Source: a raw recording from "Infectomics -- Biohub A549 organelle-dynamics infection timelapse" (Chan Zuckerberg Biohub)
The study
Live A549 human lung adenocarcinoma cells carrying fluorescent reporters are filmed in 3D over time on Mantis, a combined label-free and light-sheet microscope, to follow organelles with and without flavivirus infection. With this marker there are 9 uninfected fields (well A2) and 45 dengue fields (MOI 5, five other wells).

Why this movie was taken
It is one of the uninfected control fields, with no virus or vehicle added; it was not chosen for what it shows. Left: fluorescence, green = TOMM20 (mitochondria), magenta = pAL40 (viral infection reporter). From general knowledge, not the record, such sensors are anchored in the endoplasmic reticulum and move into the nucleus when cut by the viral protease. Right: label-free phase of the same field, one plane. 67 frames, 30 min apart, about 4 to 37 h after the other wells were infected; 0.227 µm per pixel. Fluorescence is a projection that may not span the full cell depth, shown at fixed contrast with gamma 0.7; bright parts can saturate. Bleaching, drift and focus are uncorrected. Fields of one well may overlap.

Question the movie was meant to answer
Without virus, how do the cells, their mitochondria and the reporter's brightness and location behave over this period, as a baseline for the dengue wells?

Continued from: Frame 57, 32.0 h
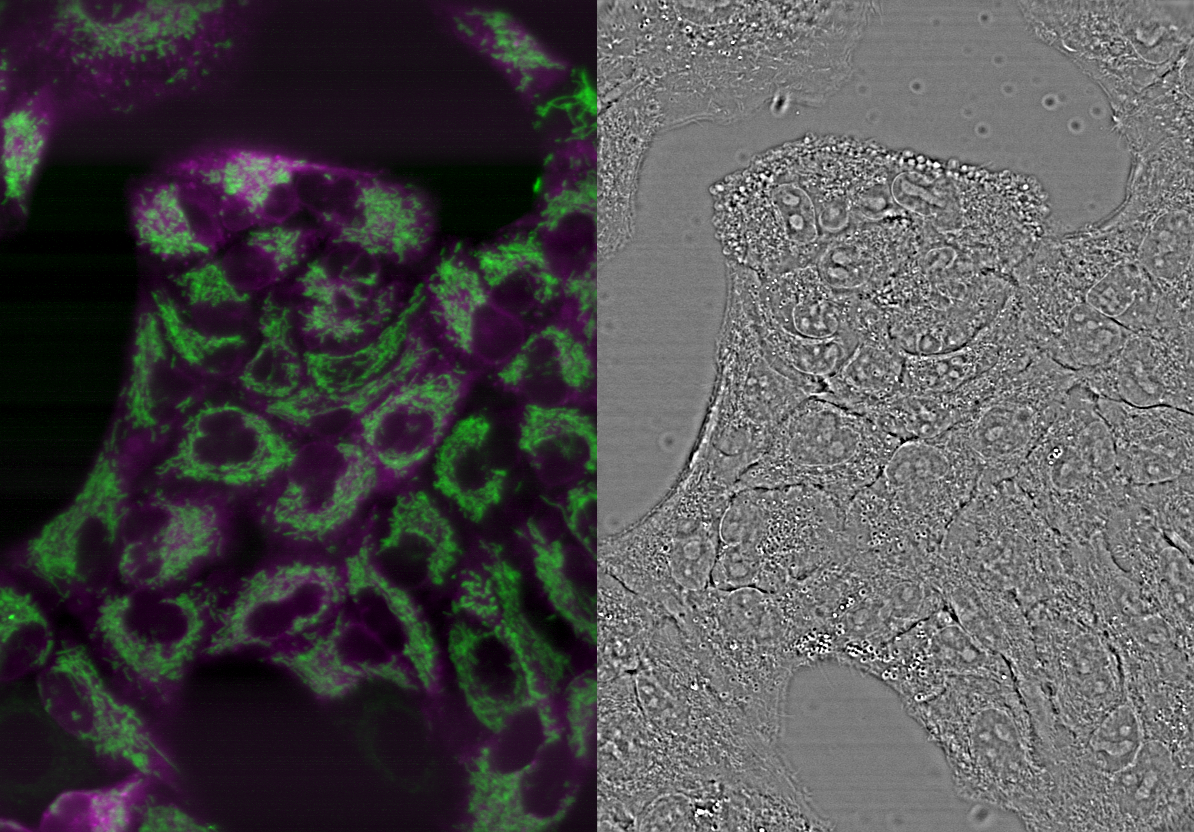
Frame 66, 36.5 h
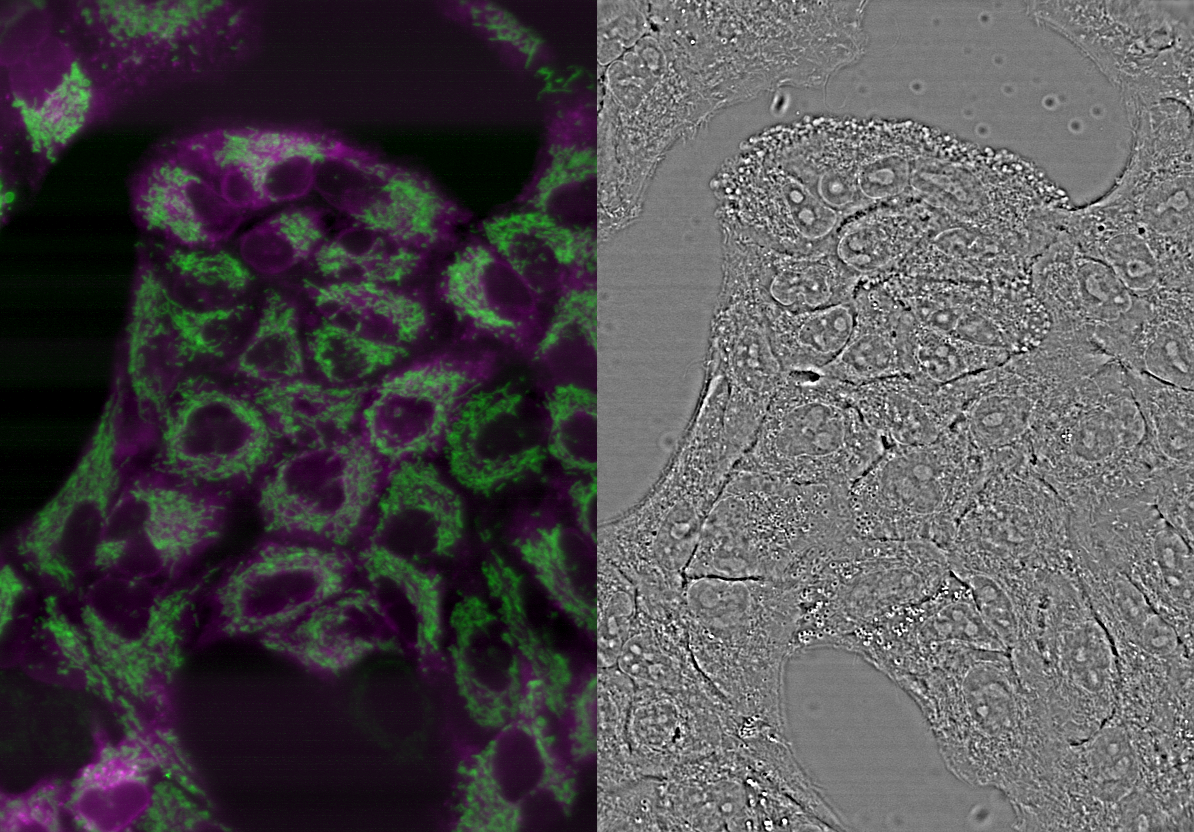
The island keeps proliferating and repacking to the end of the baseline. In the TOMM20-poor corner beside the lower island, a large cell is a bright-rimmed sphere by 33.5 h, with a central band that is probably its chromosome plate. At 34 h a smaller, sharply bounded body lies in its place; from 34.5 h it flattens around a newly outlined nucleus that persists. A second outline at the field edge is probably its sister. TOMM20 is too faint to follow.

In the upper island, radial strands in the bulging cell separate by 33.5 to 34 h into stacked bands. The crescent squeezed beneath it rounds into a compact network. No rounding precedes this, so relief of compression or separation of overlapping cells is likelier than division. Nearby, a non-dividing cell's arc gradually closes into a ring by 36.5 h, and another's C broadens around an enlarged nuclear area.

Cells from a separate group, with their own nuclei and TOMM20 caps, have advanced into the open space off the island's outer flank and now meet the large cell facing it along dark borders. Diffuse reporter remains over several nuclei, including one just inside the upper free edge that was already hazy, while others stay dark with reporter rims. Mitochondria in most cells remain threadlike, with no clear population-wide nuclear gain.

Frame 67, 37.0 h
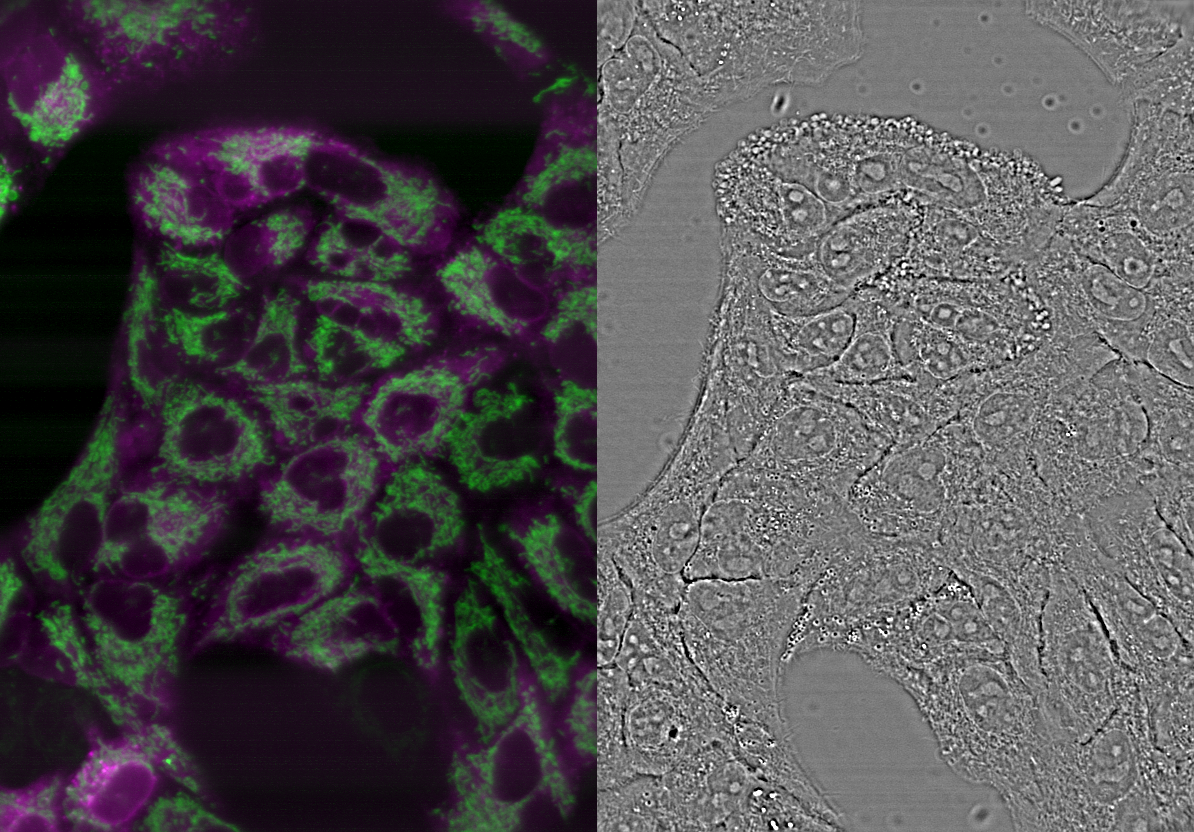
The island ends the baseline in interphase: no cell rounds up in this last half hour, and only modest organelle repositioning continues. The central cell's broad C of mitochondria now nearly closes around its nucleus through a thin upper strand. In a cell above the lower gap's inland edge, threads cup a more distinct dark nuclear area. Both fit microtubule transport or nuclear movement, and TOMM20 stays threadlike.

Along the upper free edge, one elongated nucleus looks clearly darker than its reporter-rich surroundings, while the round nucleus just inward keeps its haze. Part of this contrast may be a small change in sampled depth, since many nuclear borders sharpen together.

In the lower corner, a strongly expressing cell shows reporter across an oval nuclear area with a brighter rim. It was already bright at 36.5 h, so overlying ER, leakage or high expression could explain it without protease. Such cells make absolute nuclear brightness unreliable; dengue wells need a within-cell rise relative to cytoplasm.

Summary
These uninfected A549 cells form a proliferating epithelial island that keeps adhering, migrating and repacking. Their mitochondria form mostly threadlike networks, placed around the nucleus probably by microtubule transport, nuclear movement and crowding. Roughly twenty divisions are seen or inferred: two neighbours by 5 h, others at 7 to 11 h, a burst at 12 to 14.5 h, more at 17 and 18 h, an upper-island series at 21 to 23.5 h, and about four between 29 and 34.5 h. Dividing cells lose adhesion, round up and cleave, usually within 1 to 2 h, then respread. Networks are drawn inward and parted around probable chromosomes before passing to both daughters. Between divisions, mitochondria shift among caps, arcs and rings within hours. One interphase cell holds bead-like mitochondria at 29 to 32 h. The island becomes crowded, joins its neighbours across the lower side (9.5 h, 15.5 h), and cells from outside enter the gap along its outer flank by 33.5 to 37 h. No attached cell was seen to die; a granular, out-of-focus body about 11 to 19 µm wide that moves over a neighbouring cell from 25.5 to 31 h could be a detached dead cell.

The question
The movie answers this largely, with limits. Growth continues, and most networks remain threadlike from 4 to 37 h. The reporter dims early: background-corrected signal in the island falls by about two-thirds between 4 and 16 h, then changes little, while TOMM20 falls by about 60% over the whole movie. Two other fields of this well also dim, so bleaching, dilution by division or expression may contribute, and absolute brightness is a poor baseline. Location is steadier. Most nuclei stay darker than their cytoplasm, and hazy ones fluctuate without a sustained rise. In the lower corner, one reporter-rich lineage shows a filled nucleus at roughly 0.5 to 0.7 of its surroundings in most frames from 12.5 to 37 h, with no upward trend. By contrast, one dengue field had many brightly filled nuclei by 13.5 h, and its reporter-bright, mitochondria-poor area rose from 0.5% at 4 h to about 13% at 15.5 h; three control fields stayed near 2% or below throughout. Projection and fields from a single well still set no independent false-positive rate.

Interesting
1. Mitochondria often stay threadlike in mitotic spheres (12, 16.5, 22 h), suggesting only partial or brief fission, whereas other cultured cells show fragments from G2 through mitosis [PMC3542011]. Moderately sure; 30 min sampling and projection limit this. Test with a chromatin marker, minute-scale volumes and phospho-Drp1 staining, or Drp1 inhibition.

2. After the corner cell divides at 13 h, one daughter's single oval nucleus becomes a dumbbell and then two reporter-rimmed compartments by 14 h, without another cleavage. Its sister's nucleus lies alongside by 19 h, making the packed row that persists behind a coarsely beaded free edge. A lobed nucleus, perhaps after a segregation error, fits better than failed cytokinesis; whether the compartments stay connected is unknown. Test with DNA, lamin and membrane labels, and an actin marker for the beads.

3. Neighbours divide in clusters (5, 12 to 14, 21 to 23.5 h), perhaps from shared ancestry or local mechanics, since rounding may relieve crowding. Low confidence without statistics. Test by tracking lineages across all nine control fields, comparing division times with shuffled positions, and adding a FUCCI cell-cycle reporter.

